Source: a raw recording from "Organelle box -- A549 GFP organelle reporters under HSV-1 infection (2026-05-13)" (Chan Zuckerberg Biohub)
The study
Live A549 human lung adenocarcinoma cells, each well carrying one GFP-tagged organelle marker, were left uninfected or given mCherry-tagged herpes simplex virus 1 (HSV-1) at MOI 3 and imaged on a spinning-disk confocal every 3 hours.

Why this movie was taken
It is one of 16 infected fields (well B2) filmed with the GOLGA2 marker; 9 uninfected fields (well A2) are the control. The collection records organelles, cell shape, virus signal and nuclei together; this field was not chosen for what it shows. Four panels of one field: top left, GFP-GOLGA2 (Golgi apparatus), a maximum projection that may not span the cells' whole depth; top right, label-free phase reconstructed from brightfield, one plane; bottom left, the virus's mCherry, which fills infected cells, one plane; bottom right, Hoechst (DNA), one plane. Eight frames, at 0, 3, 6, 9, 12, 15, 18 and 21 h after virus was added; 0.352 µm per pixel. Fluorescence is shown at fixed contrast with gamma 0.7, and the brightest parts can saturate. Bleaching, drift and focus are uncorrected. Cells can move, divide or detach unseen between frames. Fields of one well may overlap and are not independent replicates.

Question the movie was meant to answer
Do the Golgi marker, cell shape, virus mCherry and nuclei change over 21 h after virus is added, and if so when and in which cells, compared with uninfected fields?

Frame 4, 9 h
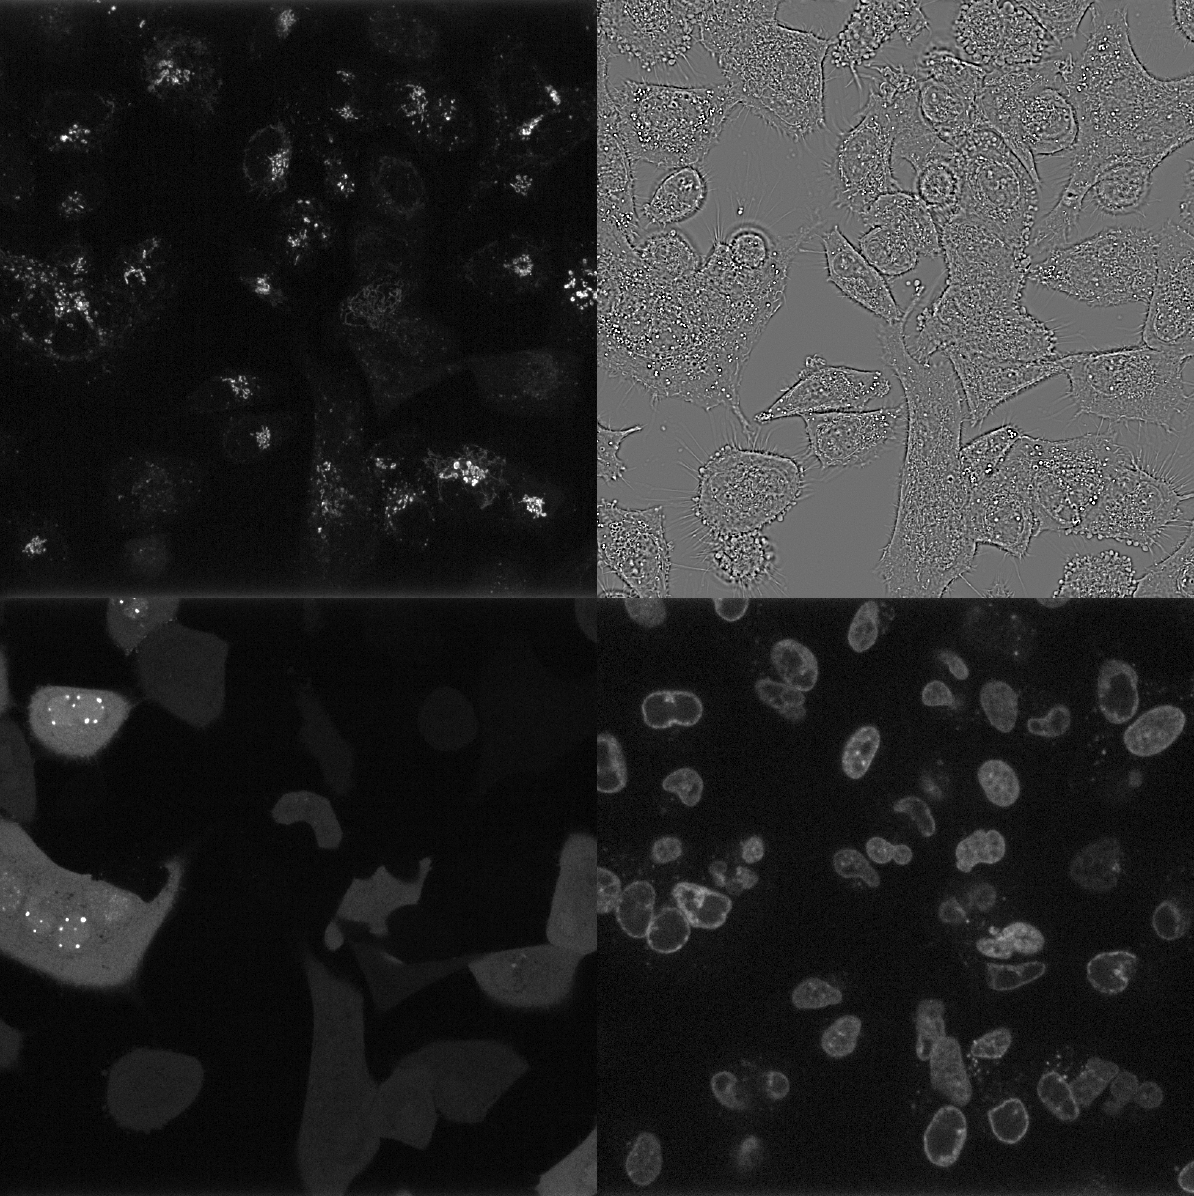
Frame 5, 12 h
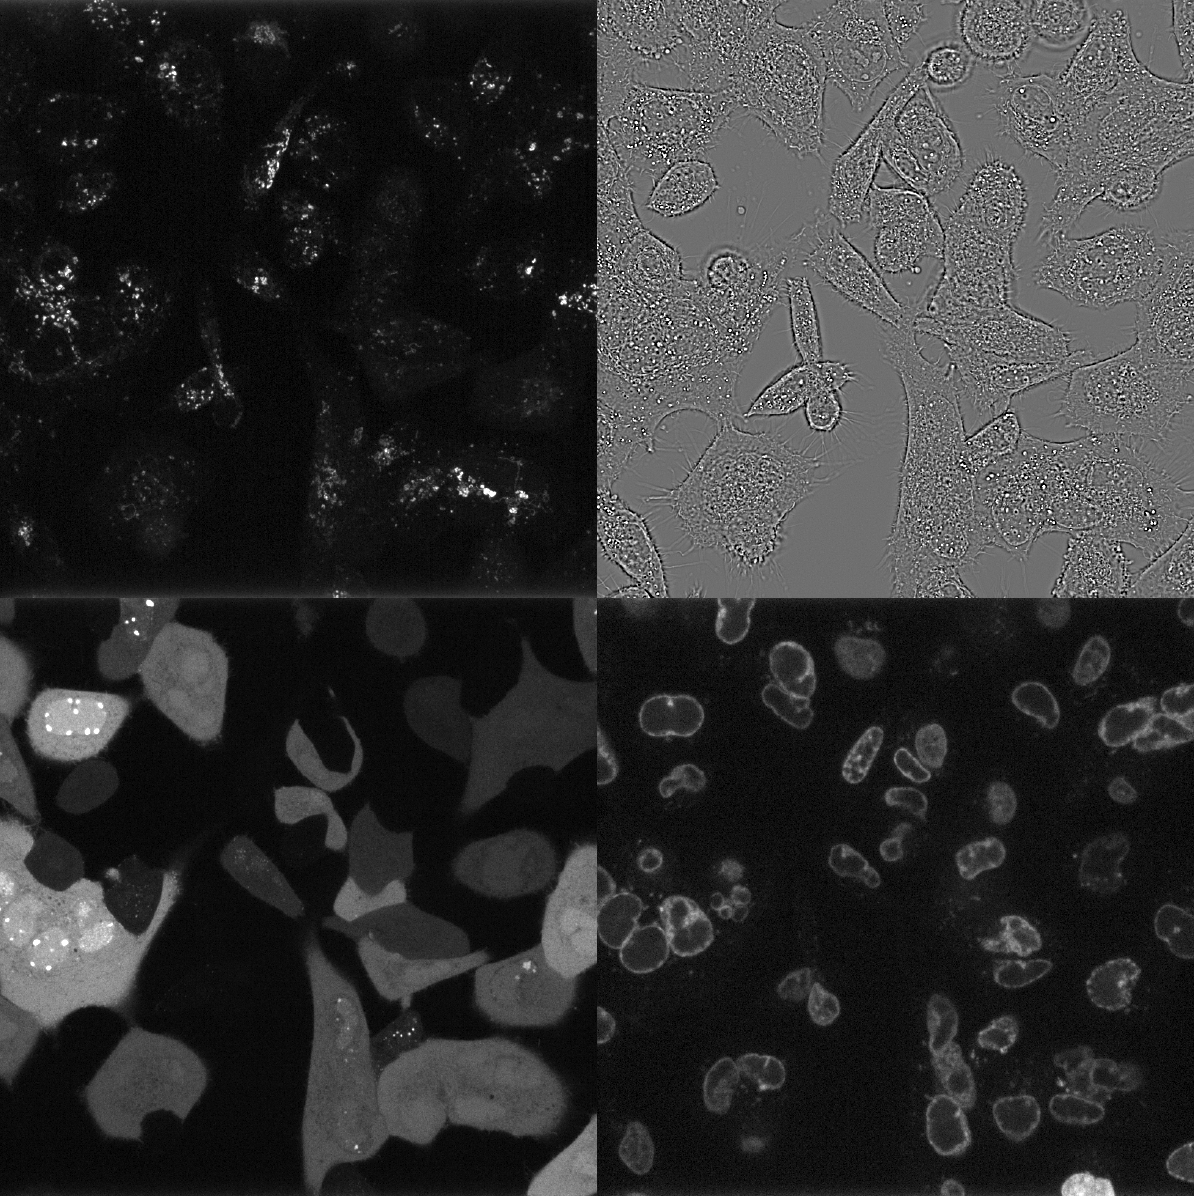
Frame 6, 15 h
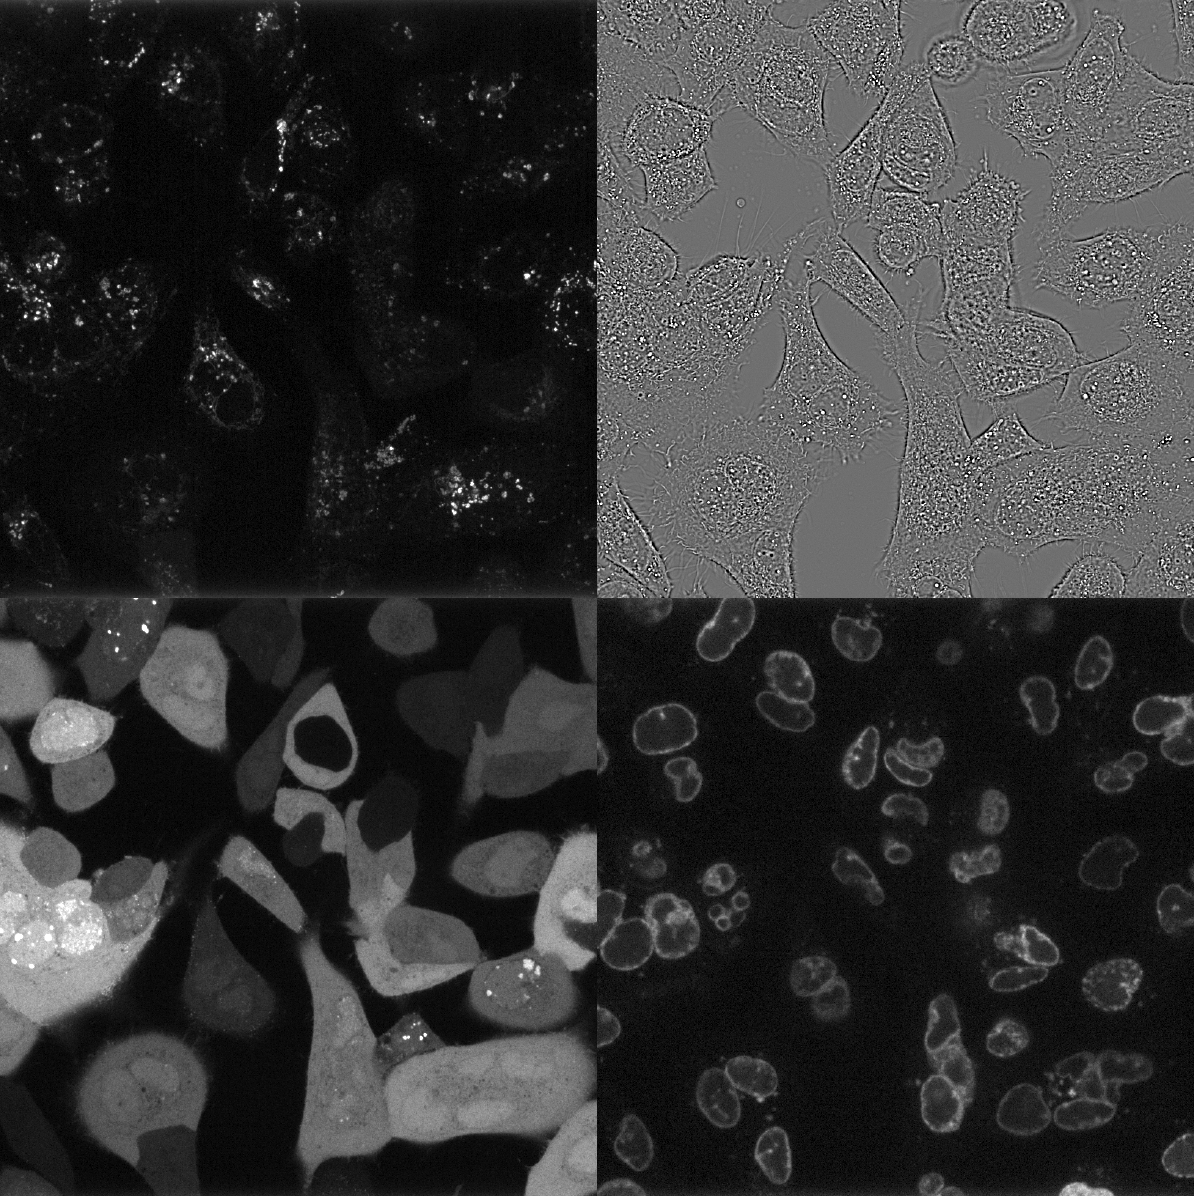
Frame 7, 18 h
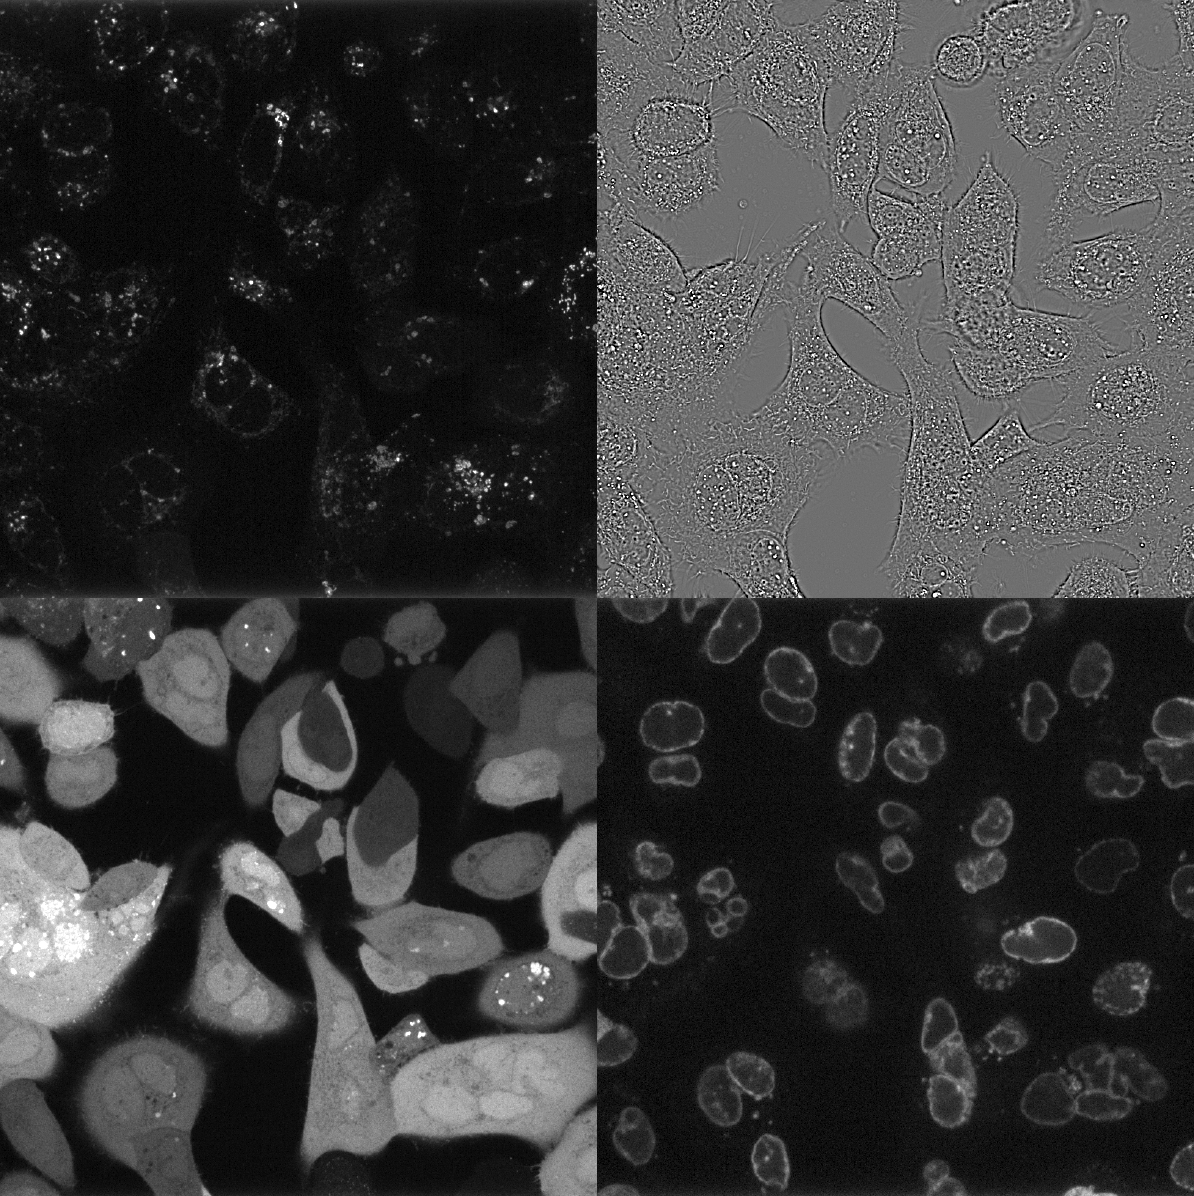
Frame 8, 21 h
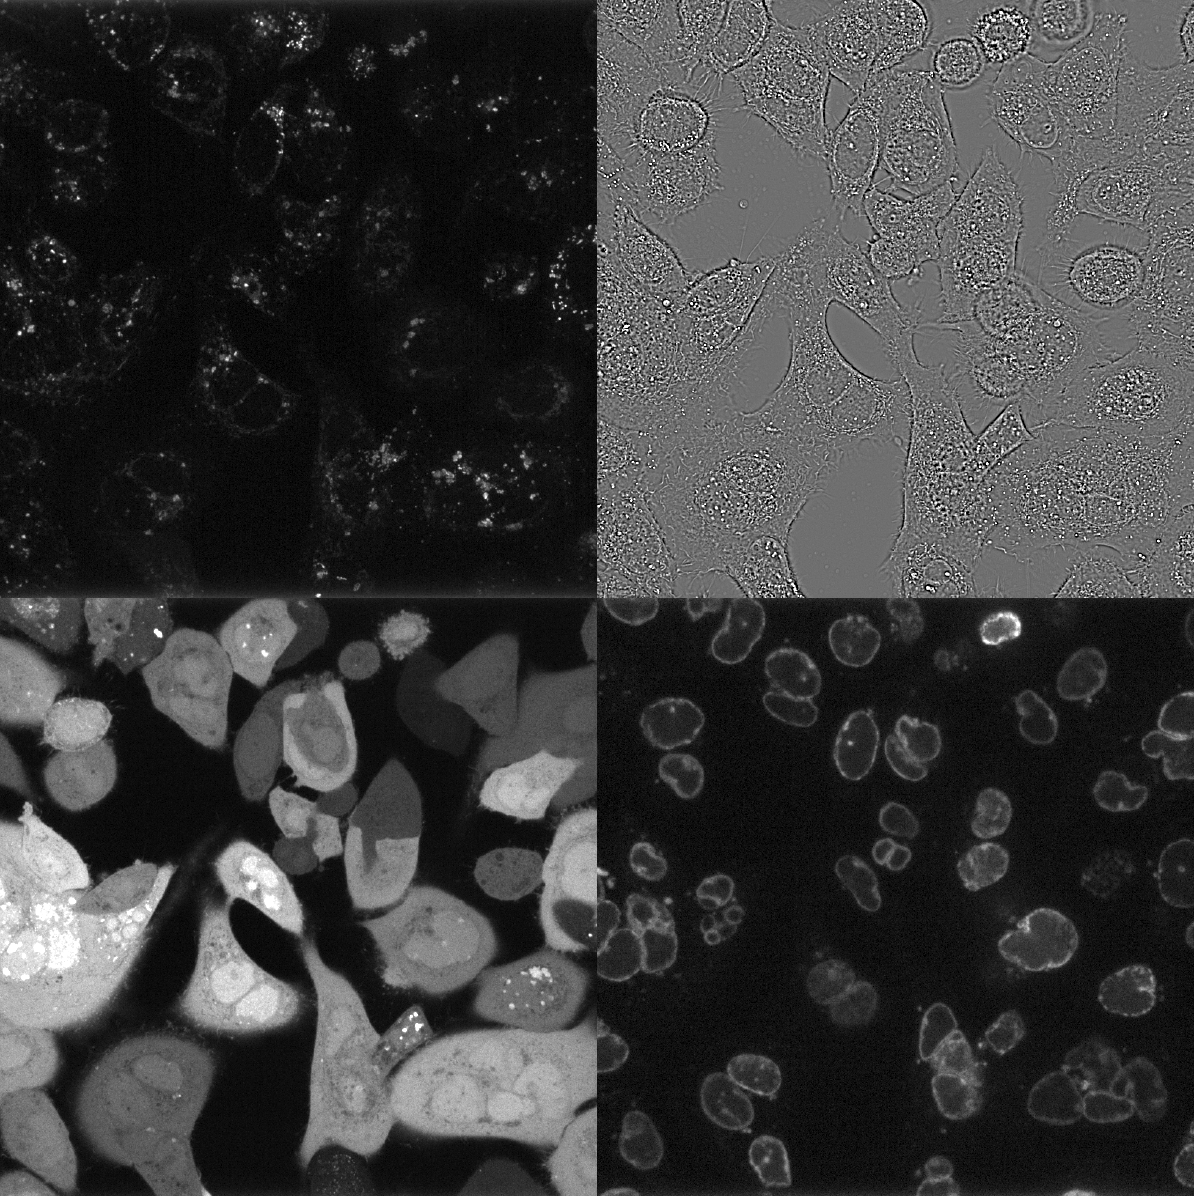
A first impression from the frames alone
Brighter infected cells repeatedly curve around dimmer neighbours, suggesting an expression-linked difference in cortical tension or adhesion. Seen: at several unfused contacts the mCherry-bright cell is concave and the dimmer cell bulges into it. Examples are the crescent around the dark cell, the bean-shaped cell, the bright strip under the dim oval cell, the indented syncytium and the two-toned pair. The notes treat these as separate events, but the shared direction of curvature is unexplained. Established: curvature at a contact reflects differences in pressure, cortical tension and adhesion, and HSV-1 remodels actin and adhesion. Inference: cells further into infection may have a softer or lower-pressure cortex and be deformed by later-stage neighbours, or may spread over them. Few contacts and a single plane limit this.

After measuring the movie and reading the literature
Brightness does not decide which infected cell bends
A few cells bright with herpes-virus marker curve around dimmer neighbours in one field, but across four fields the brighter cell was the indented one at only 35 of 88 curved contacts, so the proposed rule fails.

Tests that could not be run come first. Cortical tension, adhesion and depth need force measurements, a membrane dye or mCherry z-stacks, and the record offers a single mCherry slice. Uninfected cells have no mCherry, so contact sign has no matched control. The test that could be run, whether the brighter cell is usually the indented one, came out against the claim.

Herpes-infected A549 cells switch on viral mCherry at different times, so neighbours differ in brightness. The shapes the first reader described exist: a crescent that closes into a ring around a dark cell at 15 h, a bean cupping a dim cell, a strip under an oval cell, and an indented syncytium. At 15 h all have the stated sign, though the two-toned contact is barely curved.

Across four infected fields from one well, I linked repeated views of the same contact. The brighter cell was concave at 35 of 88: 13 of 24 in the main field and 22 of 64 elsewhere. Sign did not follow the brightness ratio (rho=-0.10, p=0.34). The procedure returned the correct direction for all 96 synthetic contacts. It is still automatic, with some merged cells and nuclear fragments, and most contacts around the named central cells failed its strict filter.

Two pairs show directly that shape need not follow brightness. In the ring, the inner cell lights up between 15 and 21 h and the log ratio falls from 2.1 to 0.3, while the wrapped arc hardly changes. Beside the right-hand syncytium, a small cell is dimmer at 15 h and brighter at 18 h, yet it bulges into its neighbour at both times; its identity across the gap is inferred.

Some measurements favour the first reader. Deep wraps in the main field were 8 of 11 bright-concave (p=0.23), and B_2_3 leaned that way at 15 h. Others counter my own first reading: cell size does not explain the sign either (larger cell concave at 46 of 88), so I dropped it. Two fields lean the opposite way (6 of 24, 4 of 19), unexplained.

The best account is selective notice of ordinary packing and overlap (inference). A single plane could produce many of these contours, since a cell resting in or over a neighbour looks wrapped; display gamma and saturation could not. Nearest known work is Listeria-infected cells squeezed by stiffer neighbours, with measured or modelled mechanics absent here. The ring resembles published descriptions of entosis, but it is one pair, open in two frames, and engulfment is untested.

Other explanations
1. Brighter, later-stage cells are softer and are indented: about 5%. Needs a consistent sign (came out against: 35 of 88), and stiffness, actin and z-stack tests (cannot be run here).

2. The ring is a true partly engulfed, entosis-like pair: about 35% for this 1 pair, compatible with the main explanation. For: closed ring at 15 h, near-background hole, own inner nucleus and Golgi spots, bent outer nucleus. Against: ring open at 12 and 18 h, inner cell still intact at 21 h, no mCherry z-stack.

3. Single optical plane through overlapping cells: about 50% as a contributor. Nuclei overlap or abut in several pairs. Pure see-through overlap is unlikely for the ring, whose hole is almost free of outer-cell signal, but one cell sitting in a cup of another would give it.

4. Fusion of oval and strip: cannot tell. At 21 h only one nucleus and near-uniform mCherry remain; the strip could have fused, moved out of plane or been covered.

5. Saturation or gamma: unlikely; at most 0.53% of mCherry pixels reach 250, and gamma cannot change a contour's direction.

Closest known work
PMC9257086 (passages opened), nearest: Listeria-infected epithelial cells, softer and less contractile, are squeezed by uninfected neighbours. Same: infection-linked mechanical mismatch between neighbours. Differs: bacterium, confluent sheet, mounding, forces modelled or measured. Nothing new is left for the curvature rule, since it fails here.

PMC10907354 (passages opened): entosis review; crescent outer nucleus, stiffness difference governs entry. Same look as the ring pair; differs: tumour context, inner cell in a large vacuole, no virus in the passages found. Left as possibly new: one such pair in an HSV-1 culture.

PMC12524069 (abstract only): stiffer inner cell enters softer host.

PMC12818678 (passages opened): HSV-1 softens the nucleus in Vero cells; not the cortex or contacts.

PMC6249643 (passages opened): holo-tomography of HSV-, vaccinia- and rhinovirus-infected cells; no neighbour curvature in the passages read.

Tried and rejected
Integral-invariant curvature under-scored thin crescents; replaced by circle fits. One run failed on a missing function. Looser and stricter sagitta, arc and region filters gave no consistent bright-concave bias. My earlier claim that size predicts which cell is indented was dropped: after de-duplication 46 of 88, p=0.75. My earlier suggestion that oval and strip fused was weakened to cannot tell. Uninfected field A_2_6 was viewed at 12 and 21 h with no obvious cell-in-cell pair, a weak negative without a cell-filling dye.

